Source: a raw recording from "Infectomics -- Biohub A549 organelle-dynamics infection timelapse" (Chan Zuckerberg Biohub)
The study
Live A549 human lung adenocarcinoma cells carrying fluorescent reporters were filmed on Mantis, a combined label-free and light-sheet fluorescence microscope. Three conditions were filmed with these markers, 81 fields each: uninfected (B2), dengue virus at MOI 5 (B3) and Zika virus at MOI 5 (B4). The collection records cell and organelle dynamics over time under these conditions.

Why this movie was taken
It is one of many fields from the Zika well, not chosen for what it shows, so it may be uneventful. Left panel: fluorescence, green = CAAX-mScarlet (plasma membrane), magenta = H2B-IFP (nucleus). Right panel: label-free phase of the same field, one plane. No channel reports which cells are infected. 11 frames, 120 min apart, from 5 h to 25 h after infection (taking the archive's 'hours post perturbation' as the first frame); no clock is printed. 0.260 µm per pixel. Fluorescence is a projection that may not span the cells' whole depth, shown with fixed contrast and gamma 0.7; the brightest parts can saturate. Bleaching, drift and focus are uncorrected. Fields of one well can overlap, so they are not independent replicates.

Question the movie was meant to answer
What, if anything, changes in the cells' membranes, nuclei, shape, number and phase appearance between 5 h and 25 h after Zika virus infection?

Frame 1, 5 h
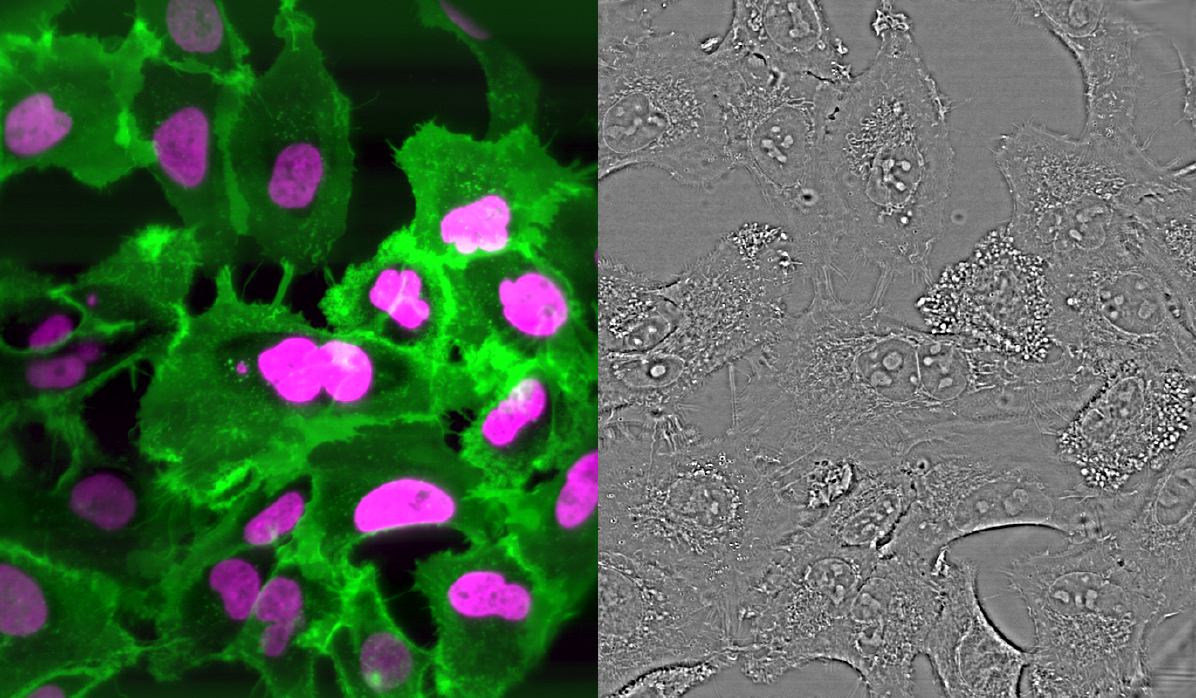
These A549 cells are an adherent lung epithelial line: each spreads on the glass, grips it with its edges and touches its neighbours. CAAX-mScarlet, anchored by its lipid tail, reports the plasma membrane and its folds, H2B-IFP reports chromatin, and phase adds nucleoli, granules and vesicles. In other work, Zika virus enters by endocytosis and copies its RNA in remodelled ER near the nucleus, releasing progeny from roughly 12–24 h; some cells then vacuolate, round up or die. The movie asks whether such changes appear here, although nothing marks which cells are infected.

At 5 h most cells look healthy: they are flat, with ruffled or spiky margins and thin strands crossing gaps, and their interphase nuclei hold clear nucleoli. None is plainly in mitosis. H2B brightness differs between cells, probably through reporter expression. One cell has two abutting nuclei and a small H2B-positive body, probably a micronucleus; such defects, like the lobed nuclei nearby, are common in cancer lines and need not be viral.

Two cells stand out, packed with refractile granules in phase and with rough, bubbly CAAX membrane. They may be blebbing, vesiculating or stressed. This early, infection cannot be assumed, so they are ones to follow.

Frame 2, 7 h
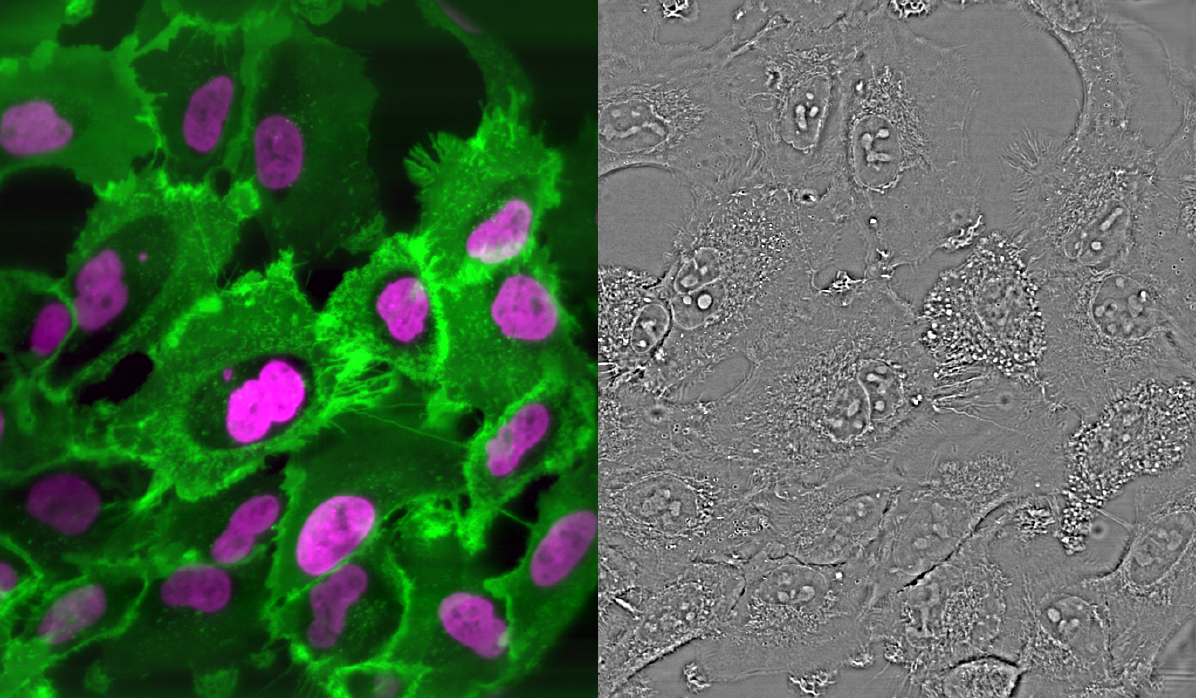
The cells are mainly crawling and reshaping, with no clear mitosis or death. The cell with paired nuclei has drawn in its body and shifted away from its neighbour, leaving a fan of thin CAAX-positive strands on that side. These are probably retraction fibres, membrane tethers still stuck to the glass where the edge pulled back. Its micronucleus-like body travelled with it.

Nearby, the nucleus that had curved around an open gap is now a smooth oval and the gap has been covered. Chromatin and lamina deform under cytoskeletal load, so the nucleus probably relaxed as that strain eased.

Both granule-packed cells survive. One has stretched out, with granules along its tapering end, and their nuclei show neither condensation nor fragmentation. That weakens the idea that they were dying, but does not tell us what the granules are. H2B is dimmer in many nuclei, more likely from bleaching or focus than histone loss. Nothing here is specific to Zika.

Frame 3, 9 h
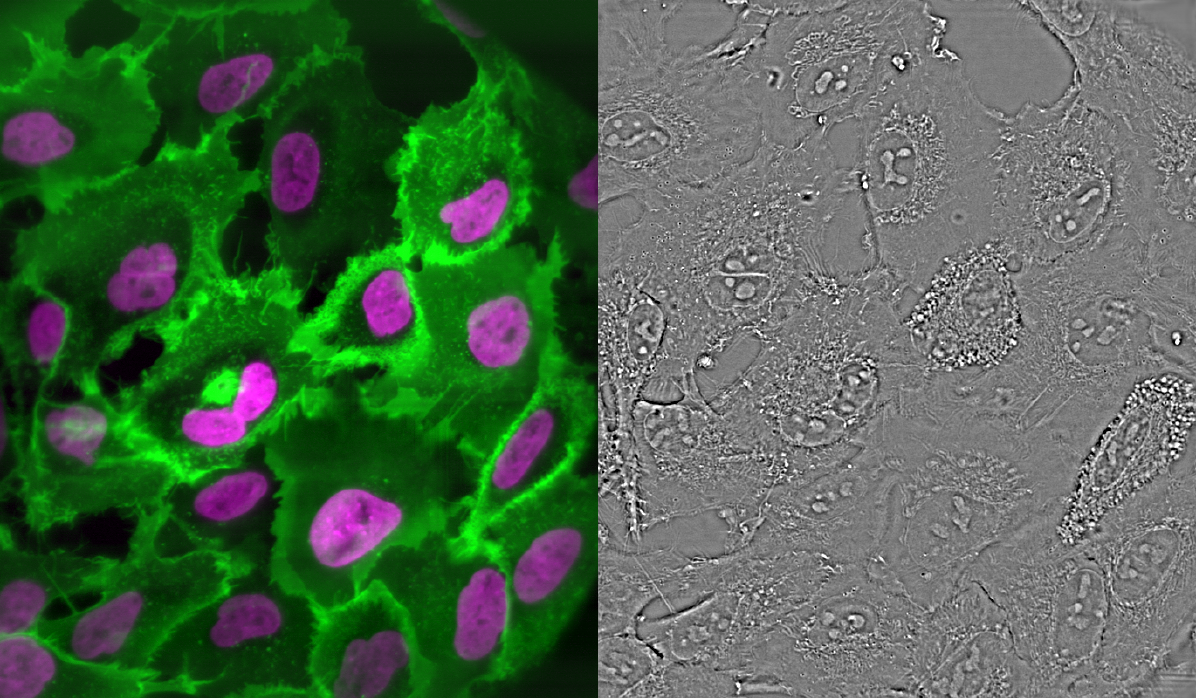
The cell with paired nuclei has remodelled its interior around its micronucleus. Its nuclei, pressed together at 7 h, now splay into a V, and a dense CAAX-positive patch several micrometres wide fills the notch. The micronucleus, compact and bright until 7 h, is now a faint, ring-like H2B body about 3–4 µm wide inside that patch. Losing its H2B signal just as membrane gathers on it suggests that its envelope ruptured, a common and irreversible fate of micronuclei (PMC8080619), and that endomembrane moved in or a degradative compartment formed. This is a guess, because no envelope or lysosome marker is present, and Golgi or endosomes around the centrosome could share the spot. Zika replication membranes derive from the ER, which this marker does not report, so the patch is not evidence of infection.

Most of this cell's retraction fibres have gone, so they probably detached or were resorbed as neighbouring cells spread thin lamellae into the area. Both granule-packed cells persist with intact nuclei: one has become more compact, while the other is a spindle with refractile granules concentrated along its edges. No cell is clearly dividing or dying.

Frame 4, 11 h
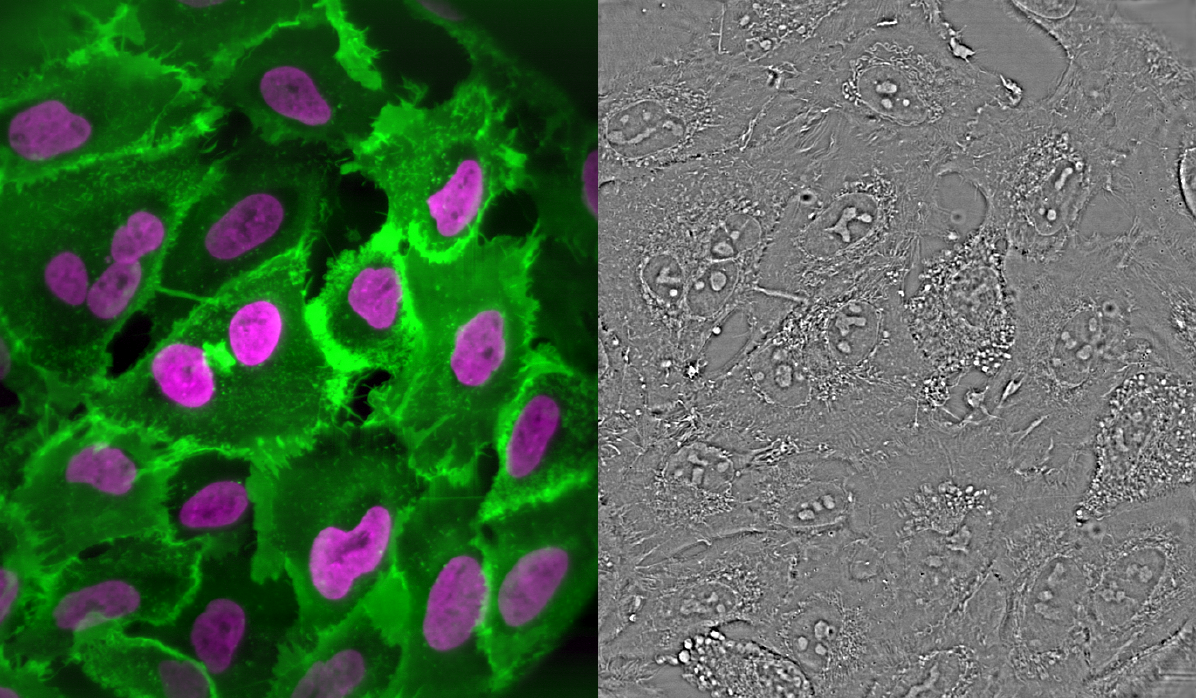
The cell with paired nuclei has moved them apart and rounded both, but it remains one binucleate cell: no CAAX boundary crosses the cytoplasm between them, and neither nucleus condensed in the frames. The CAAX-positive patch persists, smaller, between the nuclei and still encloses the faint, ring-like H2B body. Staying together through this rearrangement favours internal membrane associated with the altered micronucleus over a passing surface ruffle, though Golgi or endosomes around centrosomes may contribute. In the large flat cell nearby, another micronucleus stays compact and H2B-bright with no such patch, so a micronucleus alone does not gather this membrane. Microtubule motors probably spread the main nuclei.

Below it, the nucleus that had curved around a gap at 5 h and smoothed by 7 h is deeply indented again, with a cluster of phase granules beside the notch. Zika replication membranes can make nuclei bean-shaped in other work (PMC8699624), but a nucleus that was already bent at 5 h can deform through crowded organelles or cytoskeletal load.

Both granule-packed cells survive. One keeps thick CAAX-rich edges and trailing fibres; the spindle has spread wider, arguing against terminal rounding. A third granule-rich cell now lies at the lower edge; it may have crawled in or changed between frames.

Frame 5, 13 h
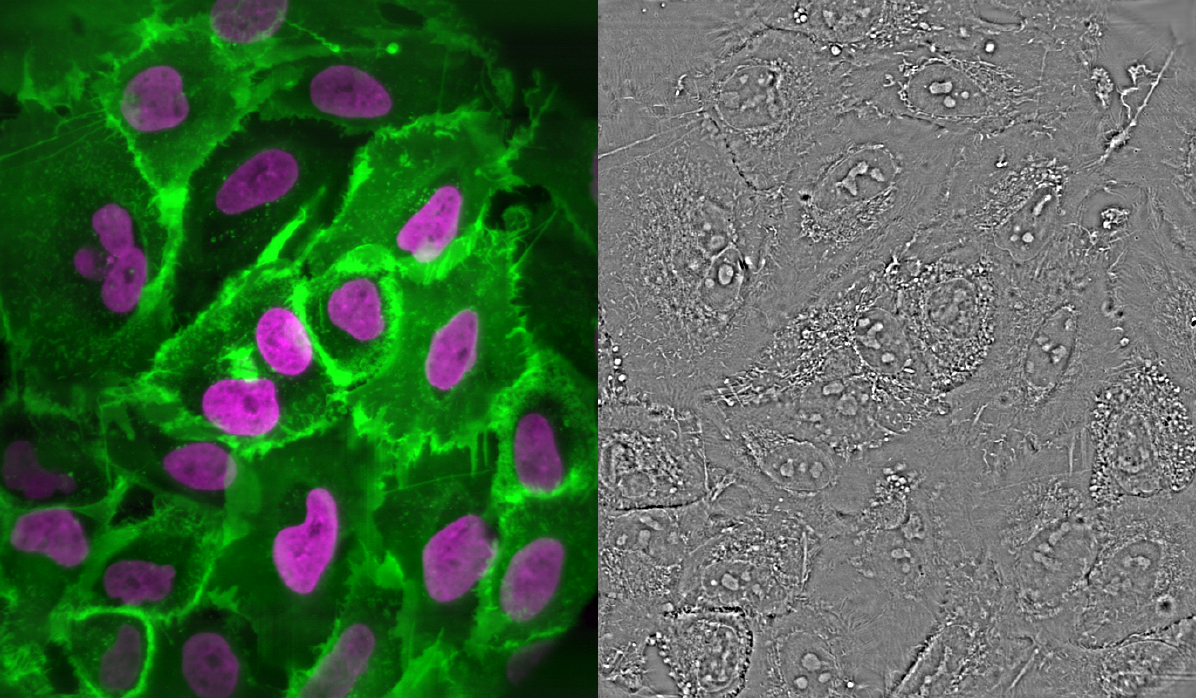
The cells are closing ranks. The central granule-packed cell has drawn in its trailing fibres and become a compact oval with a CAAX-rich rim, pressed against the binucleate cell, while neighbours have covered most of the gaps beside it. Its nucleus is intact and its phase granules look finer, so this is probably contraction and recontacting rather than death. The other granule-rich cells along the right and lower edges have also become more compact, still with uncondensed nuclei; whether infection contributes cannot be told.

The binucleate cell has narrowed, bringing its nuclei closer. The CAAX-positive patch still lies between them around the faint H2B ring and now abuts a flattened nuclear edge. Membrane has therefore stayed with the altered micronucleus for at least four hours, and the cluster may be pressing on the nucleus.

The notched nucleus below keeps its indentation with granules still alongside, so the deformation has lasted at least two hours. In the multilobed large flat cell, one nuclear body looks smaller and dimmer, perhaps through tilt, focus or overlap. No mitosis is visible.

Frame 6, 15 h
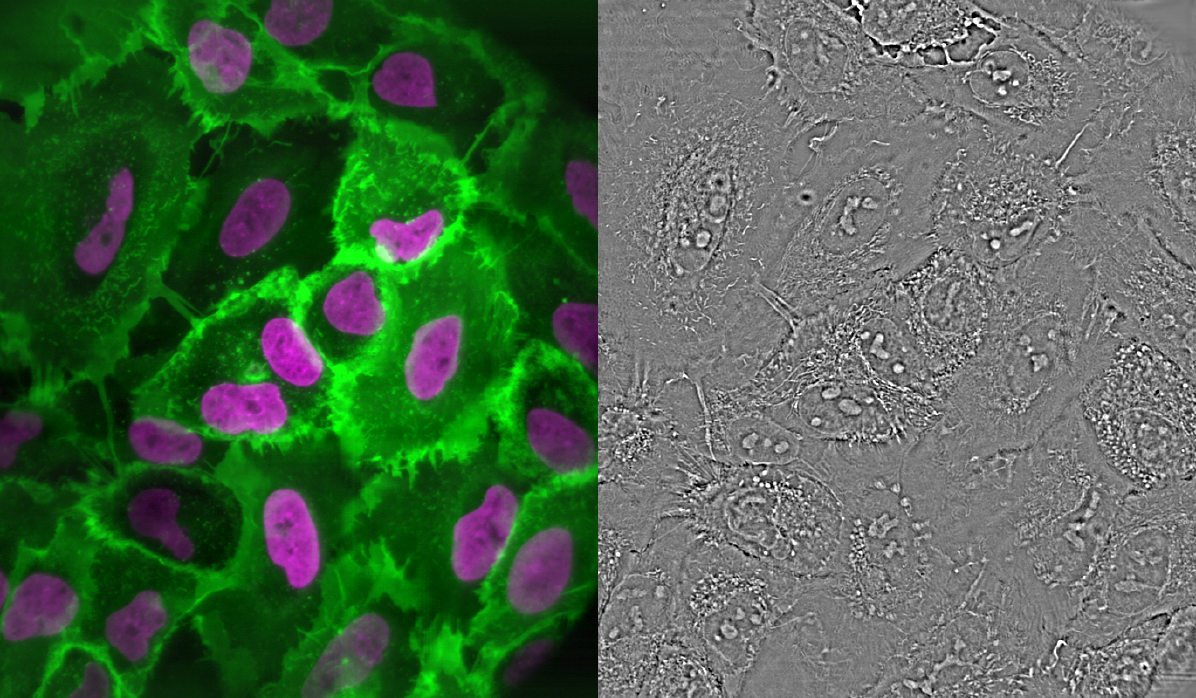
Nuclear shape is following how these cells pull on their neighbours. Above the central granule-packed cell, a cell with bright H2B has contracted from a broad sheet into a compact polygon with a ruffled surface. Its nucleus, oval at 13 h, is now bent and pressed to the edge, with phase granules and CAAX puncta on its concave side. Contraction and crowded organelles probably shape it; Zika replication membranes could too, but are not visible here.

The indented nucleus followed since 11 h has mostly straightened and its phase granules have moved along its flank, which favours a reversible deformation over a fixed inclusion. In the binucleate cell, the CAAX-positive patch has shrunk to a small remnant around the faint H2B body. The membrane is leaving while the altered micronucleus stays, so the gathering was transient. The nucleus beside it keeps a shallow notch.

The right-hand granule-rich cell is rounder and densely vesicular but keeps an intact nucleus. No mitosis or nuclear fragmentation is visible at 15 h, so there is still no clear cytopathic effect.

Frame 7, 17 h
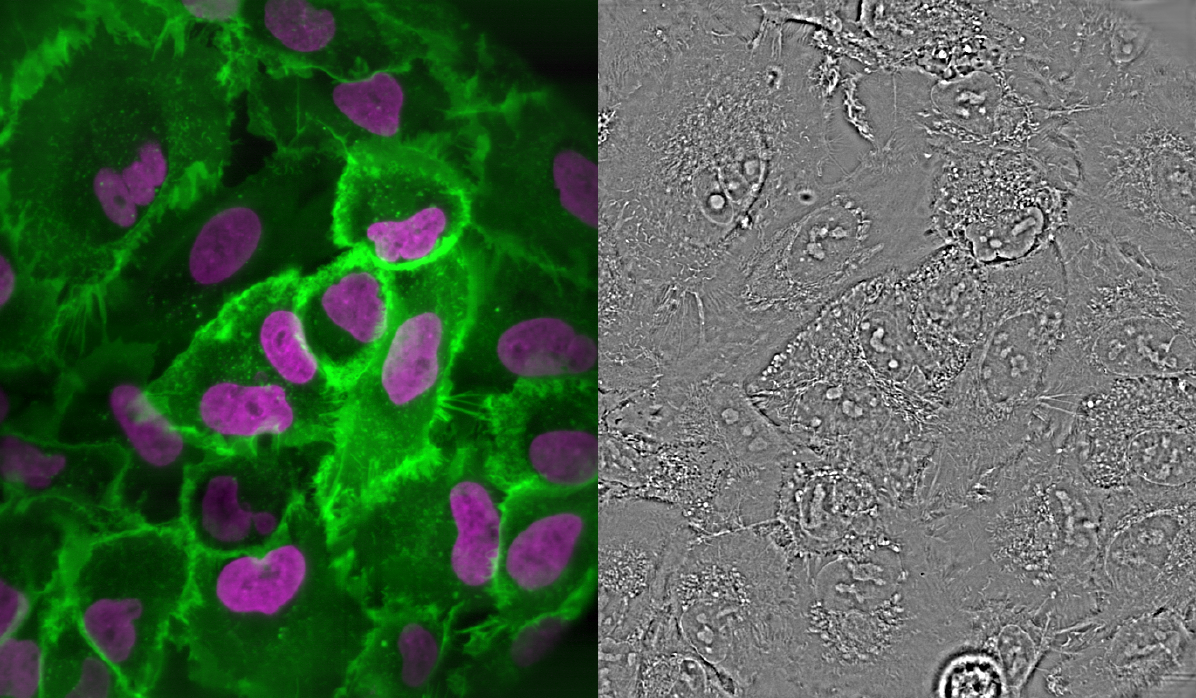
Neighbours appear to be bending one another's nuclei. The cell with the dim, multilobed nucleus has shifted and now presses against the cell below, whose nucleus, indented at 11 h and straightened by 15 h, has become kidney-shaped with its notch facing that contact. Its phase granules lie on the opposite side, so mechanical load at the contact is likelier than organelles filling the notch. The dim nucleus now shows a small bud-like lobe, still apparently connected.

The sheet beside the binucleate cell has narrowed into a wedge, leaving taut CAAX-positive fibres, probably retraction fibres, along its side. The bright-H2B cell above has contracted further, with a thick CAAX rim and dense phase granules. In the binucleate cell the CAAX remnant is gone, and the faint H2B body stays between the nuclei without it. The altered micronucleus has thus outlasted the membrane that gathered on it.

A round, refractile body has appeared at the lower edge. It lacks a distinct H2B or CAAX signal, so it may be a detached, dying cell lying above the fluorescence projection; mitotic rounding is not excluded, and a link to Zika cannot be established.

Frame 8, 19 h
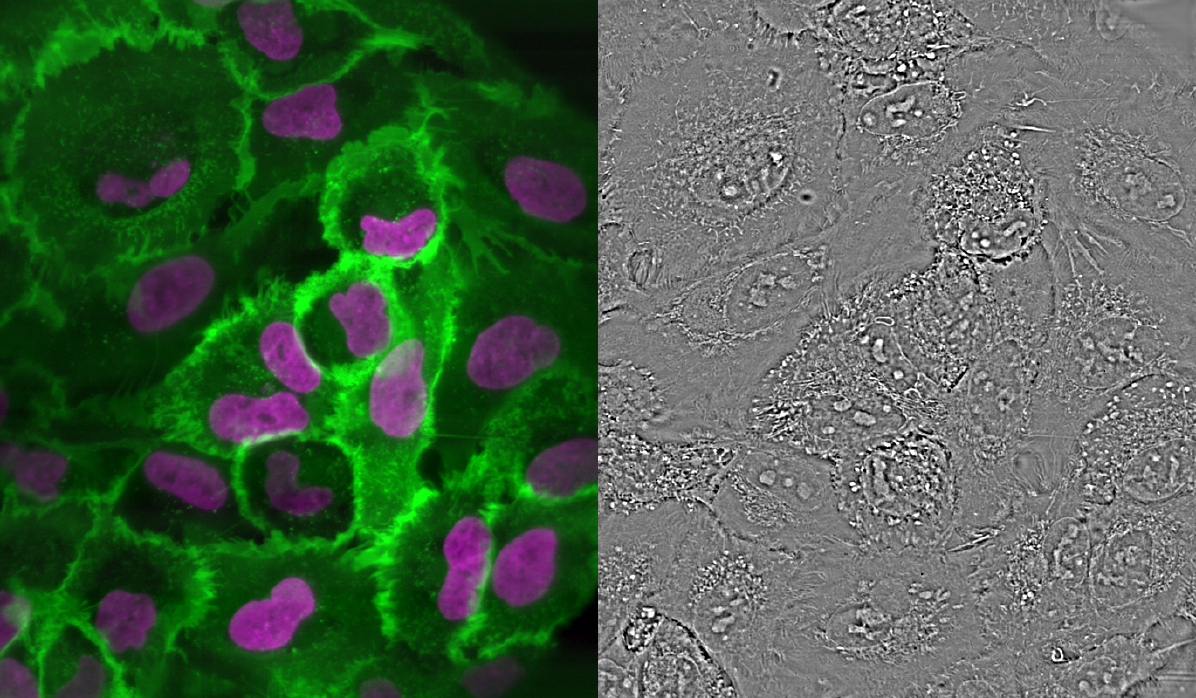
The crowded cells are compacting and pressing on one another. The cell with the dim multilobed nucleus has moved away from its lower neighbour and contracted into a compact, granule-rich body against the binucleate cell. A CAAX-rich band lines the nuclear edge facing that contact, probably stacked or steeply tilted membrane. The dim nucleus is now a continuous L-shape, so the bud seen at 17 h was probably a lobe. The nucleus left behind keeps a notch and a protruding lobe, so its deformation has outlasted the close contact; contact alone may not explain it.

The central granule-packed cell also indents the binucleate cell while its own nucleus becomes more lobed. The remnant of the micronucleus persists between the paired nuclei, still faint and free of gathered membrane.

The round refractile body is gone, with no obvious daughter pair; it probably floated off or left the field. Nuclei remain uncondensed, without clear mitosis or a Zika-specific effect.

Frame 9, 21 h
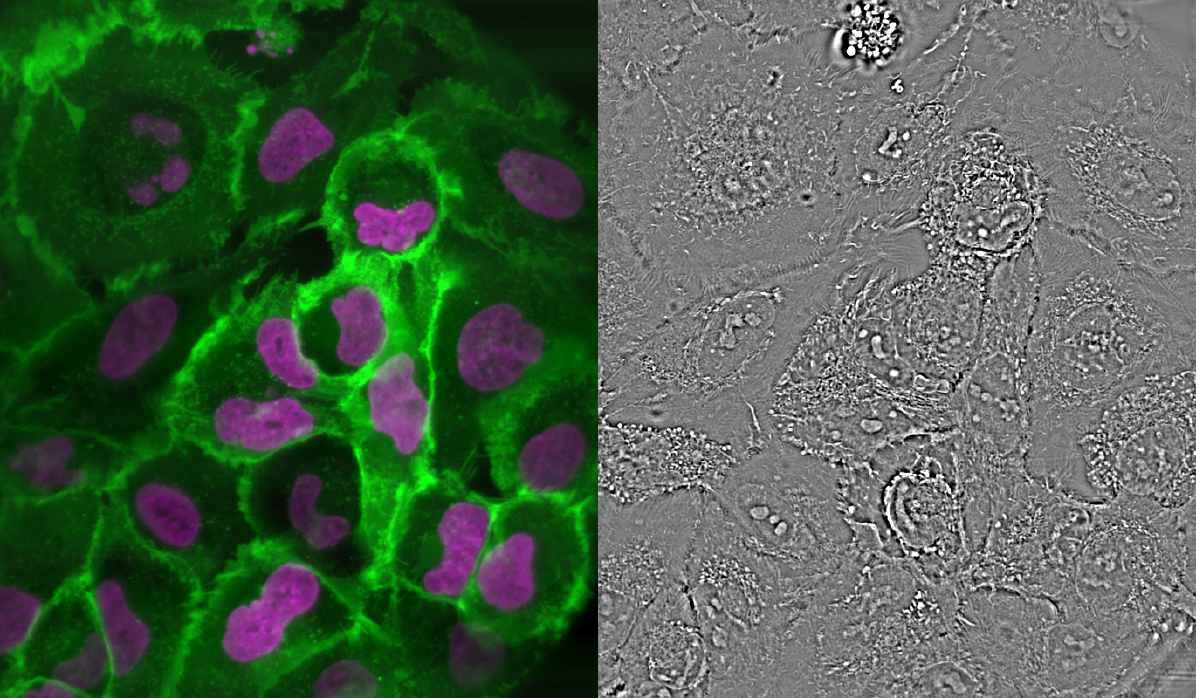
One cell has died, the first clear death in this field. At 19 h the granule-packed cell at the upper edge still had an intact nucleus. It is now a detached-looking cluster of refractile spheres with only small, compact H2B-positive fragments and weak CAAX signal. Chromatin breaking up along with the cell body within two hours fits apoptosis, probably caspase-driven. Zika could trigger this, but uninfected A549 cells also die occasionally, so one death does not establish the cause. Its neighbour's nucleus has become rounder and moved away.

The large flat cell differs: its joined nuclear lobes now appear as several separate bodies around a granular centre, yet the cell remains spread. Its total H2B signal is about half that at 17 h, more than most neighbours lost, so parts of the lobes have probably shifted out of the projected depth. The apparent separation is therefore uncertain, and this is not plainly apoptosis.

Several compact cells now have nuclei curved around a CAAX-poor zone, including the central granule-packed cell and the dim-nucleus cell. Zika-remodelled ER can make nuclei bean-shaped in other work (PMC8699624), but Golgi, centrosome or contraction could too, and uninfected cells filmed in parallel show the same shape by 21 h.

